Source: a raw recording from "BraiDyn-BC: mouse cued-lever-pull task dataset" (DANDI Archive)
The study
25 head-fixed mice learned over 15 sessions to pull a lever after a tone for water while the dorsal cortex was imaged. The same mice were also imaged at rest and, after training, under anaesthesia during sensory stimulation. The collection was made to relate cortex-wide activity to movement and to behavioural change during learning.

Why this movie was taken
It is one awake resting-state recording, after training day 15, of female mouse VG1-GC#125 (VGluT1-Cre::Ai162, 220 days old), satiated. The lever was free, with no tones or rewards; no pulls or licks were detected, and load-sensor body movement stayed about 0.8 to 1.4 times the session average. GCaMP6s in excitatory neurons reports population calcium through the intact skull, not single cells. Left panel: blue-excited fluorescence, fixed contrast. Right panel: blue minus violet dF/F against each pixel's 25th percentile in this clip, black -11.2%, white +39.4%; some blood-flow signal remains on vessels. Olfactory bulbs at top, visual cortex at bottom, left hemisphere on the left. The 59.4 s excerpt has 199 frames, about 0.3 s apart, each averaging 9 raw frames, so faster changes are blurred. Motion-corrected by the authors; no bleaching correction. Scale not recorded. The excerpt was not chosen for its content and may be uneventful.

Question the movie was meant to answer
How does activity across the dorsal cortex vary over time and between regions in an awake mouse without task events?

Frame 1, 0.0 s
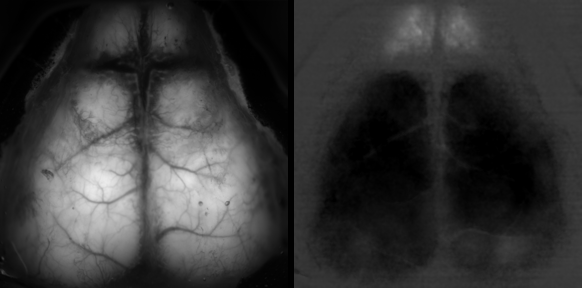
The excitatory neurons of both hemispheres begin this clip in a widespread lull, while the olfactory bulbs are active. The preparation exposes the dorsal cortex through intact skull: frontal and motor areas behind the bulbs, somatosensory cortex further back and to the sides, retrosplenial cortex along the midline and visual cortex at the rear. VGluT1-driven GCaMP6s reports calcium entering glutamatergic cells as they fire, summed over many cell bodies, dendrites and axons. In other work, callosal and thalamic connections tie matching areas of the two hemispheres together, and arousal and small movements raise activity broadly. With no tones, rewards or pulls, the recording asks what this network does by itself.

In the blue-minus-violet panel, most of frontal, motor and somatosensory cortex lies well below its own 25th-percentile level, nearly alike on the two sides, so fewer excitatory cells are probably firing together than usual. Posterior cortex is less depressed, with a faint patch in right lateral visual cortex. Both bulbs sit above baseline in a patchy pattern, plausibly sniff-driven mitral and tufted cell activity, though breathing was not measured here. The paler lines along the veins and midline sinus are probably residual blood signal rather than neurons.

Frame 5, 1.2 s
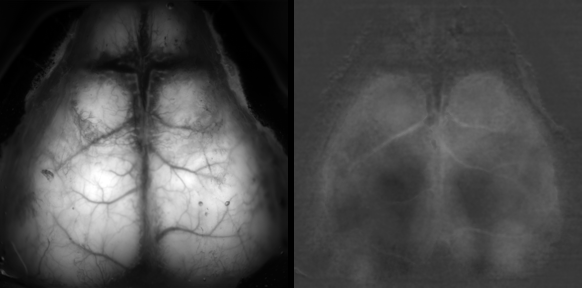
The cortex leaves its lull in sequence, with visual cortex first, frontal cortex next and medial parietal-somatosensory cortex last. Excitatory neurons in right lateral visual cortex fire together at 0.3 s, while much of somatosensory cortex sinks further. The matching left patch joins by 0.6 s, clearly weaker than the right. That order fits callosal recruitment or a shared thalamic drive with unequal strength, and 0.3 s sampling cannot separate them.

Medial cortex and much of the right hemisphere begin to recover by 0.6 s, ahead of the left, which catches up by 1.2 s. Both frontal-motor areas then hold the largest surplus in cortex, about 7% above baseline, while a medial parietal-somatosensory patch on each side lags near baseline and the visual patches fade. The bulbs fall to baseline as cortex rises, so the two are not simply driven together. A brief arousal shift or small movement could lift cortex this broadly; neither was resolved here.

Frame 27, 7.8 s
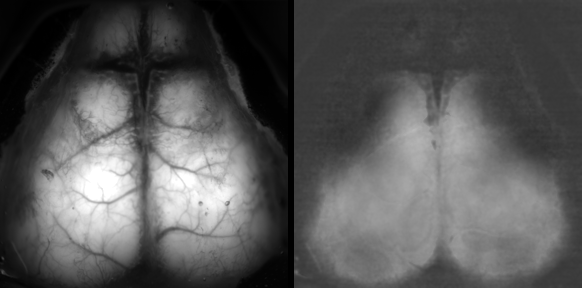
The excitatory network swings between two opposed bilateral patterns, an anterolateral one and a posteromedial one, and goes there and back before settling. Firing first rises across most of cortex at 1.5 s, strongest in both frontal lobes, and has largely gone 0.3 s later. By 2.4 s frontal-motor cortex and a strip along its lateral edge fire strongly while somatosensory and visual cortex sink below baseline. Compact paired parietal-somatosensory patches stand out at 2.7 s. Anterolateral neurons then stay active until 4.5 s, although medial frontal firing briefly lapses at 3.0 s.

By 5.4 s the pattern has reversed: visual cortex bursts, more on the right, parietal neurons are active and anterolateral cortex has sunk slightly. Anterolateral neurons fire again at 5.7 to 6.0 s as the visual burst wanes, and most of cortex is near baseline by 6.6 s. By 7.8 s medial frontal, somatosensory, retrosplenial and visual neurons are all recruited while anterolateral frontal cortex is left out. The midline sinus stays darker than its banks, arguing against a mainly blood-driven rise. In lightly anaesthetised mice, fMRI shows 3 s patterns in which default-mode-like and lateral cortical networks oppose each other (PMC7869084). Shared thalamic, callosal and neuromodulatory input probably synchronises the hemispheres here, and small face movements remain possible.

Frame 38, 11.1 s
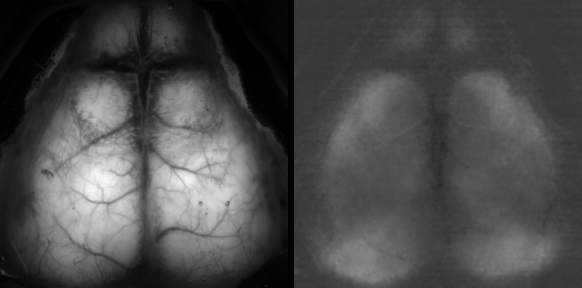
Visual cortex now breaks away from the posteromedial network, so my two-pattern seesaw was too simple. Medial frontal and parietal-somatosensory neurons weaken by 8.4 s and partly re-engage at 9.0 s, while visual cortex remains less active. Both visual areas then strengthen by 9.6 s, and at 9.9 s anterolateral cortex briefly joins a nearly cortex-wide elevation.

Visual cortex peaks at 10.2 to 10.5 s, about 30% above baseline laterally, and anterolateral neurons fall to or below baseline by 10.5 s. At 11.1 s they rebound on both sides and medial cortex drops to near baseline, leaving visual activity reduced but still raised. Falls this fast approach GCaMP6s's own decay, so local firing probably stopped abruptly. With no task cues, visual thalamic or cortical feedback drive could sustain the posterior activity.

The bulbs begin to rise as medial cortex quiets, as in the opening lull, perhaps through a sniff or facial movement. The sharper vessel and skull edges at 10.5 s are mostly a sub-pixel alignment residue that follows the activity, not evidence of movement.

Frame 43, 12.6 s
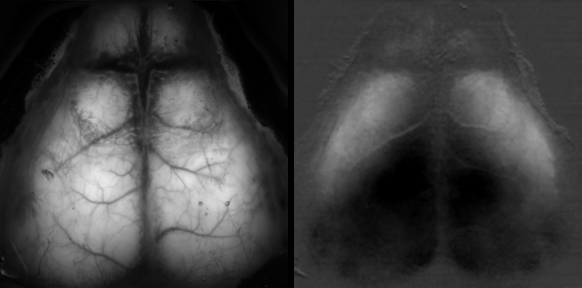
The cortex returns to the anterolateral pattern of 2.4 s, this time through a stepwise shutdown that starts at the midline. At 11.4 s retrosplenial and medial frontal cortex fall to or just below baseline and anterolateral neurons weaken again, while visual cortex holds and the bulbs brighten. By 11.7 s medial frontal, parietal and posterolateral sensory cortex are all slightly below baseline on both sides. Anterolateral frontal and lateral somatosensory neurons climb from 11.7 s through 12.6 s as midline and parietal cortex sink further; visual cortex holds out longest, collapsing by 12.3 s.

At 12.6 s the deepest trough is in medial parietal-somatosensory cortex, where values reach the display's floor. The midline sinus, darker than its banks at 11.4 s, is now paler than the cortex beside it, so the deep trough is probably mostly lost excitatory firing, though blood signal may add to the first midline drop. Withdrawn thalamic drive or local inhibition could silence these cells together while orofacial-motor circuits engage, perhaps with an undetected face movement.

The bulbs fade as medial cortex reaches its minimum, which weakens my suggestion that they rise whenever it quiets.

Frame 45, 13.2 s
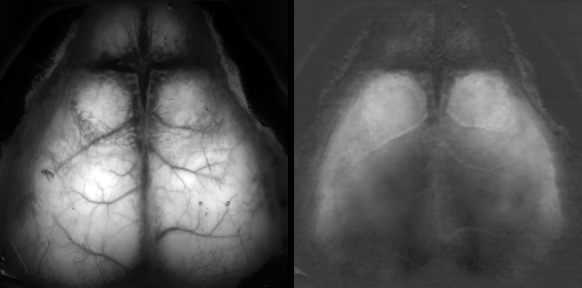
The anterolateral network re-ignites and this time recruits medial frontal neurons, while the posterior shutdown lifts. At 12.9 s, frontal and lateral firing eases as parietal, retrosplenial and visual cortex climb partway out of their trough, with the right side slightly ahead. By 13.2 s excitatory neurons in both frontal lobes fire strongly right up to the midline, and the active lateral strip reaches further back through somatosensory cortex. The frontal midline sinus is now darker than its banks, which favours neurons over blood as the source.

Medial parietal cortex is back near baseline, but patches of medial visual and retrosplenial cortex stay low. Because front and rear now rise together, the opposition seen at 12.6 s is not obligatory; a broad arousal or movement-related drive, strongest in motor areas, probably adds to it. The bulbs barely change, so they are not carried along with this surge. The abrupt rear edge of frontal activity follows veins, whose residual blood signal may sharpen it.

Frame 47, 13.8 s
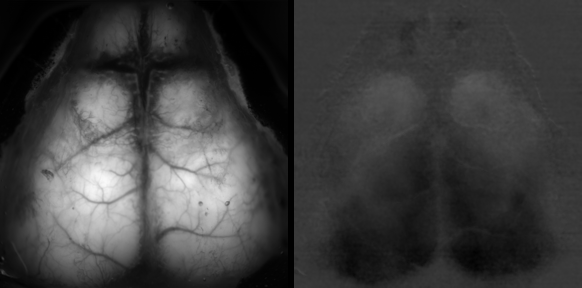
The broad drive of 13.2 s is withdrawn, and excitatory firing falls across nearly the whole dorsal cortex. Frontal and lateral somatosensory neurons ease first, at 13.5 s, when parietal cortex has hardly changed and visual cortex has slipped only slightly. By 13.8 s the lateral strip has sunk to about baseline and frontal cortex keeps only a small surplus, while retrosplenial, medial parietal and especially visual cortex drop well below baseline on both sides.

Front and rear fall together, as they rose, which supports a shared gain signal, perhaps arousal, laid over the regional patterns. Unlike at 12.6 s, the deepest trough is now visual rather than medial parietal, so posterior shutdown is not one fixed state; visual thalamic input or local inhibition may set where it is deepest. The steep frontal loss suggests firing stopped abruptly rather than tapered. Delayed blood inflow after the surge could deepen the troughs, since correction is incomplete. Small patches of the bulbs also dip.

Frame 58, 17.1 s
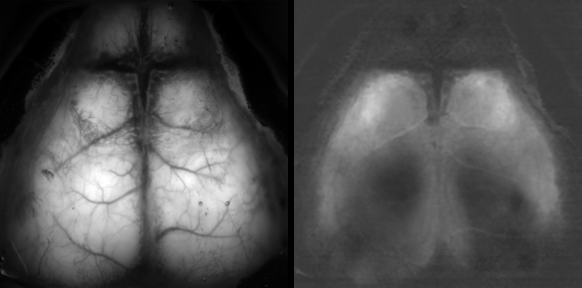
The cortex drops into its broadest trough since the opening lull, then rebuilds from the front. At 14.4 s excitatory firing falls even in anterolateral cortex, deepest in lateral and visual areas, and the bulbs dip too. By 15.0 s both frontal lobes and the lateral somatosensory strip fire again while the rear stays low. Medial frontal neurons and the strip's rear then drop out by 15.6 s, leaving anterolateral cortex active alone through 16.5 s.

Posterior recovery starts in retrosplenial and medial visual cortex by 15.9 s and widens at 16.5 s, leaving a silenced parietal-somatosensory band. At 17.1 s medial frontal cortex and the strip's rear rejoin together, retrosplenial cortex exceeds baseline, and only medial parietal patches remain modestly low.

As at 13.2 s, the frontal lobe and rear strip switch on together over a more persistent anterolateral core, suggesting a second, intermittent drive, perhaps arousal or face movement. The pale retrosplenial band may include sinus blood signal, but its breadth favours neurons.

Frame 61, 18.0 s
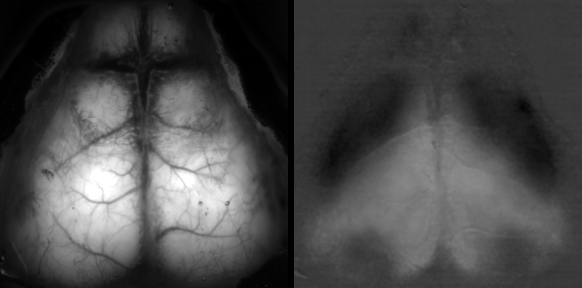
The network flips from the anterolateral to the posteromedial pattern within 0.9 s, through an intermediate state rather than a direct swap. At 17.4 s, frontal firing falls steeply while neurons along the midline, from medial frontal to retrosplenial cortex, stay active along with the rear of the lateral strip. Parietal-somatosensory cortex, the trough at 17.1 s, has already climbed above baseline. By 17.7 s it is among the most active areas, while anterolateral cortex drops below baseline and lateral visual cortex dips on both sides.

At 18.0 s the anterolateral trough deepens as posteromedial firing strengthens, and the visual areas recover to about baseline, again lagging their neighbours. This front-to-back order resembles the propagating cortical waves described in other resting mice, though a sequence of thalamic drives could look the same. The opposition of 7.8 s therefore recurs, now with its transition resolved. The midline sinus remains darker than its banks, favouring neurons over blood as the source.

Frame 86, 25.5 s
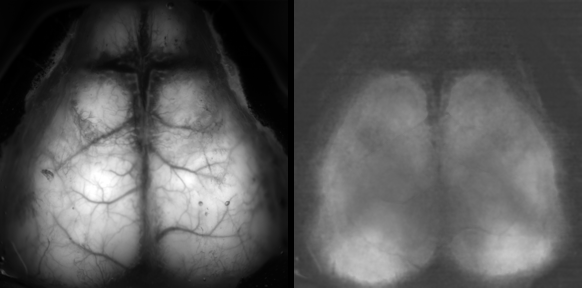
The posteromedial and anterolateral networks keep alternating, but visual cortex and two sets of small somatosensory patches increasingly follow their own course. Visual neurons, near baseline at 18.0 s, burst by 18.9 s on top of the posteromedial pattern. As that burst fades, medial frontal neurons and a far-lateral pair of somatosensory patches, probably whisker or face cortex, stand out at 19.8 s. An anterolateral trough returns at 20.4 s, then gives way within 0.9 s: by 21.6 s frontal neurons and the lateral strip are active, while midline retrosplenial and parts of visual cortex are low.

A compact patch of parietal-somatosensory neurons stands out on the left at 20.4 s and on both sides from 21.0 s. Activity around lever pulls peaks almost at this site in a task recording of the same mouse, so limb or nearby body cortex is likely, and a small postural adjustment could drive it.

The posteromedial pattern returns at 23.1 s, this time including visual cortex, over an anterolateral trough that deepens at 23.4 s, then flattens into a mild, widespread rise at 24.3 s. The far-lateral patches flare again at 25.2 s. At 25.5 s frontal, lateral somatosensory and especially visual neurons are active together, while retrosplenial cortex is less raised. Anterior and visual activity are therefore not obligatory opposites; separate thalamocortical drives, perhaps atop shared arousal, could combine them.

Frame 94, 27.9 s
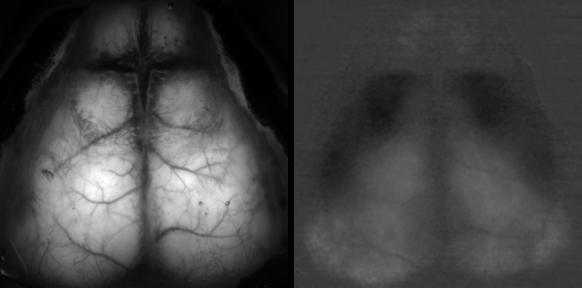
Visual cortex breaks out of its shared activity with frontal cortex and produces the strongest burst so far. At 25.8 s frontal, lateral and visual neurons are still active together. By 26.4 s frontal firing has collapsed to about baseline, parietal and midline retrosplenial neurons have been recruited, and both visual areas reach the display's ceiling, more extensively on the left; frontal cortex slips slightly below baseline at 26.7 s. The visual burst persists through 27.0 s, then shrinks to a modest surplus by 27.6 s, fast enough to suggest that firing stopped sharply. The posteromedial pattern remains, reaching medial frontal cortex before retreating at 27.9 s as anterolateral frontal and lateral somatosensory neurons sink below baseline.

A small body, face or eye movement may raise visual cortical gain or change retinal input. None was resolved here, and the recorded body movement stays near its usual level; the sharper skull and vessel edges are mostly an alignment residue that follows the brightness itself. The posteromedial-anterolateral opposition outlasts the visual burst, which supports partly separate drives.

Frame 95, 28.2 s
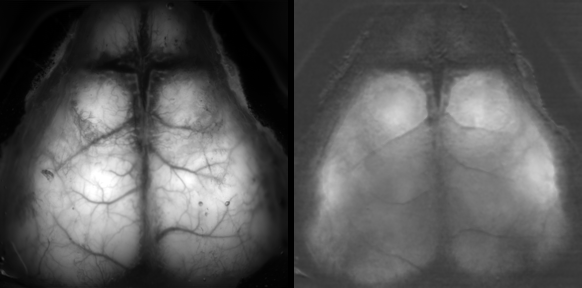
The anterolateral network jumps from a clear trough to a strong bilateral surge within a single 0.3 s step. Excitatory neurons across both frontal lobes and in the lateral somatosensory strip ignite together, brightest in the frontal centre and in a compact lateral patch on each side, stronger on the right. Unlike at 15.0 s, parietal and visual neurons are not shut down. Parietal activity nearly doubles and visual cortex keeps its modest surplus, so the surge is added to the posterior pattern rather than swapped for it, as at 13.2 s.

Such abrupt, matched onset suggests a shared drive, probably thalamic or arousal-related. The frontal-lateral pairing would fit motor and orofacial sensory cortex engaged by a small face movement. No licks were detected, but in a task recording of the same mouse frontal cortex and the lateral strip rise together within about 0.6 s of lick and lever bouts. A sub-pixel alignment residue and remaining vessel signal may exaggerate the venous rear borders of frontal activity. The dark midline sinus and little-changed bulbs argue against a global optical or blood-driven rise.

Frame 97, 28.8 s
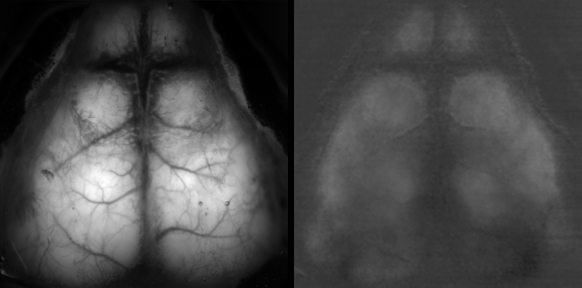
The surge collapses over 0.6 s, twice as long as its onset, exposing the compact parietal-somatosensory patches seen at 21.6 s. At 28.5 s frontal and lateral neurons ease only modestly, while midline and parietal cortex weakens and the lateral patches persist. The steep loss comes by 28.8 s: frontal lobes and lateral strip keep a mild surplus, retrosplenial cortex reaches about baseline, and lateral visual cortex dips lower, most clearly on the right.

The paired parietal-somatosensory patches do not ignite anew; they stand out because they lose less activity than their surroundings. Their recurrence at the same sites supports a distinct limb or trunk circuit, perhaps held up by postural feedback, though no matching movement is shown. Broad loss across front and rear fits withdrawal of a shared drive, as at 13.8 s.

The bulbs rise at 28.5 s, before the steep cortical loss, and hold that level through it, so they follow separate input, possibly a sniff.

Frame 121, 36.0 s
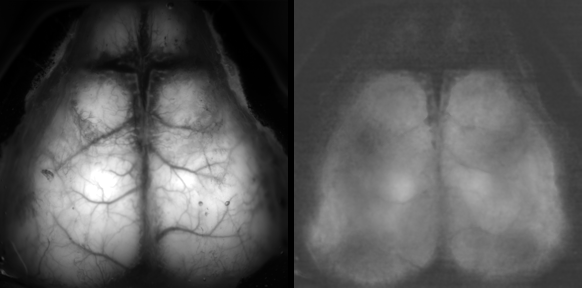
The cortex falls into a deep posterior trough over a persistent anterolateral core, then passes through a frontal surge and the posteromedial pattern to a nearly cortex-wide rise. From 29.4 s somatosensory and lateral visual firing is strongly reduced, while anterolateral neurons stay about 10% above baseline, lapsing only near 30.0 s, when the bulbs are also slightly raised. Both frontal lobes are active by 31.2 s, then firing narrows again to the anterolateral core through 33.0 s, with a brief, weak visual burst at 32.7 s.

At 33.3 s medial frontal, parietal and retrosplenial neurons join the core within one 0.3 s step, so the core again precedes a broader drive. That fades by 33.9 s, and at 34.8 s anterolateral cortex is deeply low while parietal neurons keep a weak surplus, which strengthens into the posteromedial pattern at 35.4 s.

At 36.0 s frontal, midline and lateral neurons are active together, and the paired parietal-somatosensory patches exceed their surroundings, most sharply on the left. Unlike at 28.8 s, they have gained activity rather than merely lost less, which strengthens the case for a distinct limb or trunk circuit. Broad arousal probably lifts the rest; the dark midline sinus and near-baseline bulbs argue against a global optical or blood-driven rise.

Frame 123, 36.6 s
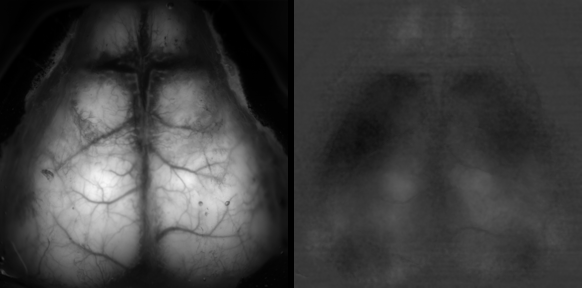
The shared drive collapses from front to back, leaving a weak posteromedial pattern made by unequal loss rather than fresh recruitment. Anterolateral frontal neurons give way first: by 36.3 s they are near baseline, already lower in a left lateral patch, while midline frontal, parietal and lateral somatosensory cortex keep a reduced surplus. By 36.6 s anterolateral cortex is deeply low on both sides, more so on the left, midline cortex is near baseline and both visual areas have dipped.

The front-first order recalls 17.4 s, but there parietal firing rose as frontal firing fell. Here both fall, so a frontal trough need not accompany posterior activation. The parietal-somatosensory patches fade too, yet again outlast their neighbours, compact on the left and broader on the right, perhaps through continuing limb or trunk feedback. The frontal sinus turns paler than its banks, favouring lost neuronal firing over blood. The bulbs rise by only about 1% at 36.3 s and are easing again at 36.6 s, so they do not track the collapse.

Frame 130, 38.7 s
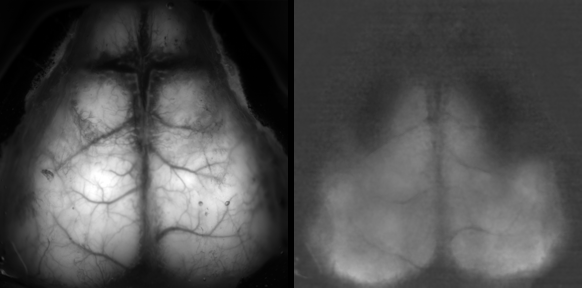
The front-first collapse proves to be a brief pause: excitatory neurons in both frontal lobes fire again by 36.9 s, and visual cortex joins a mild, nearly cortex-wide rise at 37.2 s. A shared drive, perhaps arousal, has probably returned, though a lateral frontal-somatosensory spot on each side lags, most clearly on the left.

By 37.8 s anterolateral activity has dropped to about baseline, while medial frontal, parietal, retrosplenial and especially visual neurons fire strongly. Visual firing persists but retreats toward its rear margin by 38.4 s as parietal activity eases. Meanwhile posterolateral somatosensory cortex, first active on the right, strengthens on both sides, and by 38.7 s parietal cortex is fully engaged again as the anterolateral trough deepens. The posteromedial network's parts thus wax at different moments, perhaps through corticocortical input or successive thalamic drives. The compact parietal-somatosensory patches blend into this activity, so a limb-specific signal no longer stands out. The dark midline sinus favours neurons over blood, and the bulbs fade to about baseline.

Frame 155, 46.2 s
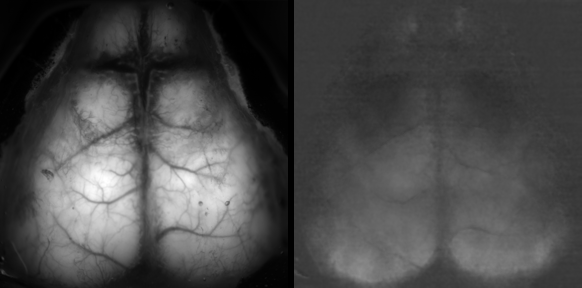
Visual cortex stays above baseline throughout while the rest of the cortex moves from the posteromedial pattern to the anterolateral one and back. At 39.6 to 39.9 s, excitatory neurons in lateral visual cortex burst on both sides while medial frontal neurons strengthen. By 41.1 s, frontal cortex and the lateral somatosensory strip are active and medial parietal and retrosplenial firing has dropped to about baseline, yet visual activity remains, stronger on the left. The same combination holds through 42.9 s. This supports a visual drive, thalamic or feedback, partly independent of the two-network alternation.

By 43.8 s, frontal activity has faded into a weak, broad rise, which is almost gone at 44.4 s. At 45.0 s the compact parietal-somatosensory patch reappears on the left, with only a weaker counterpart on the right, so its limb or trunk input need not be symmetrical. At 45.3 s frontal, somatosensory and retrosplenial neurons rise together within one 0.3 s step, the left patch highest of all. By 45.9 s that surge has flipped into a posteromedial pattern led by retrosplenial and visual cortex, with anterolateral cortex at about baseline, and the pattern is weakening at 46.2 s. A brief shared drive, perhaps arousal or a posture shift, could account for the 45.3 s surge. The bulbs stay within about 2% of baseline.

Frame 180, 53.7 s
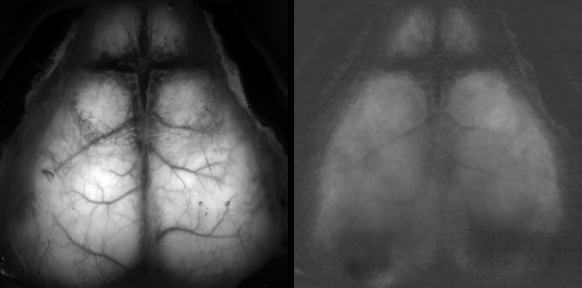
Visual cortex ends its long surplus abruptly, and two frontal surges follow, separated by a spell led by body and face areas. Between 46.5 and 46.8 s anterolateral neurons ignite as visual firing drops below baseline. Visual cortex recovers by 47.4 s, active together with anterolateral cortex across a silenced medial frontal band. Both visual areas burst from 48.3 s as the posteromedial network strengthens, frontal cortex joins at 48.9 to 49.2 s, and by 49.8 s the burst has shrunk while anterolateral cortex falls deeply.

Both frontal lobes surge at 50.7 s and fade by 51.3 s, leaving visual cortex below baseline and the compact parietal-somatosensory patches standing out in nearly symmetrical pairs. A second pair, farther lateral and probably whisker or face cortex, peaks at 52.2 s together with a frontal rise and outlasts it through 53.1 s, as frontal cortex sinks. Frontal lobes and the lateral strip fire again broadly at 53.7 s, with visual cortex near baseline.

The bulbs brighten from about 50 s and stay raised through frontal surges and troughs alike. In rodents sniffing and whisking are phase-locked (PMC4887653), and a bout of both, perhaps with a posture shift, could explain this sequence, but neither behaviour is visible.

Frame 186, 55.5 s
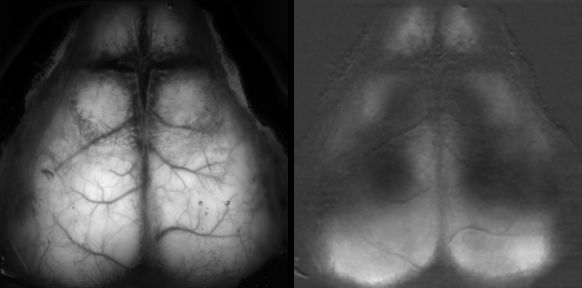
Visual cortex flips from silence to a strong bilateral burst, with retrosplenial neurons leading and somatosensory cortex left out. Frontal firing ends first: by 54.3 s it has shrunk to the anterolateral core, which fades slowly but never quite goes out. As somatosensory cortex sinks into a paired trough, a weak retrosplenial and medial visual surplus emerges by 54.6 s and strengthens along the midline by 55.2 s, more on the left. Lateral visual neurons, still near baseline on the right, then ignite on both sides by 55.5 s.

This medial-to-lateral order fits recruitment through the reciprocal retrosplenial-visual connections known in mice (PMC7438634), though staggered thalamic drives could look the same. Unlike at 26.4 s, parietal-somatosensory neurons stay silent, so my "posteromedial network" is not a single unit. The dark midline sinus favours neurons over blood. Sharper skull edges accompany the burst, but they follow the brightness through image alignment and do not reveal a movement. The bulbs stay raised, and brighten at 54.9 s, as frontal cortex quiets, so the two are again separable.

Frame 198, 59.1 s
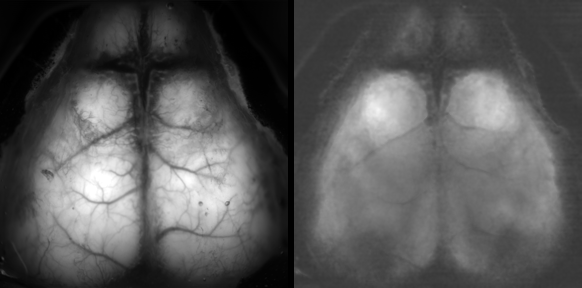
The visual burst peaks, burns down to its lateral core, and gives way to two frontal surges in quick succession. At 56.1 s lateral visual neurons are at the display's ceiling on both sides, and the anterolateral core is extinguished, so it merely outlasted 55.5 s. Frontal cortex slips below baseline by 56.7 s as visual firing contracts laterally, fading to a modest surplus by 57.9 s. A decline spread over more than a second fits tapering drive plus GCaMP6s decay, unlike earlier abrupt stops. The bulbs reach their highest level of the clip at 57.0 s, while frontal cortex is low.

Anterolateral neurons then ignite in a single step at 58.2 s, more on the left, to about 25% above baseline, while medial frontal cortex joins only weakly. They fall back almost to baseline by 58.8 s, when small paired somatosensory troughs remain. By 59.1 s both frontal lobes fire strongly, with the lateral strip and, more weakly, parietal and retrosplenial cortex; lateral visual cortex is left close to baseline. The core thus fires once alone and once with a broader, perhaps arousal-related drive. The bulbs have faded before the first surge, so they follow separate input. Without task events, this cortex recombines semi-independent bilateral networks within seconds.

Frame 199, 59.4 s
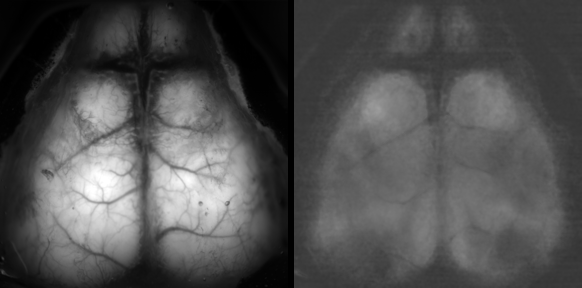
The frontal surge is already collapsing as the clip ends, and the loss is selective. Excitatory neurons in both frontal lobes and the lateral somatosensory strip lose roughly half their surplus in one 0.3 s step, while medial parietal and retrosplenial cortex changes little. A fall this steep, given GCaMP6s's slow decay, suggests firing stopped abruptly. Because medial cortex holds most of its surplus, withdrawal of a motor- or face-related drive fits better than a loss of global arousal.

The anterolateral core outlasts the rest, most clearly on the left, as in earlier surges. A lateral frontal-somatosensory spot behind it dips on each side, near the sites that lagged at 36.9 s, perhaps a separate circuit. Lateral visual cortex stays close to baseline.

The bulbs stay at a steady, modest surplus while frontal cortex falls, so the frontal collapse does not carry them with it in either direction.

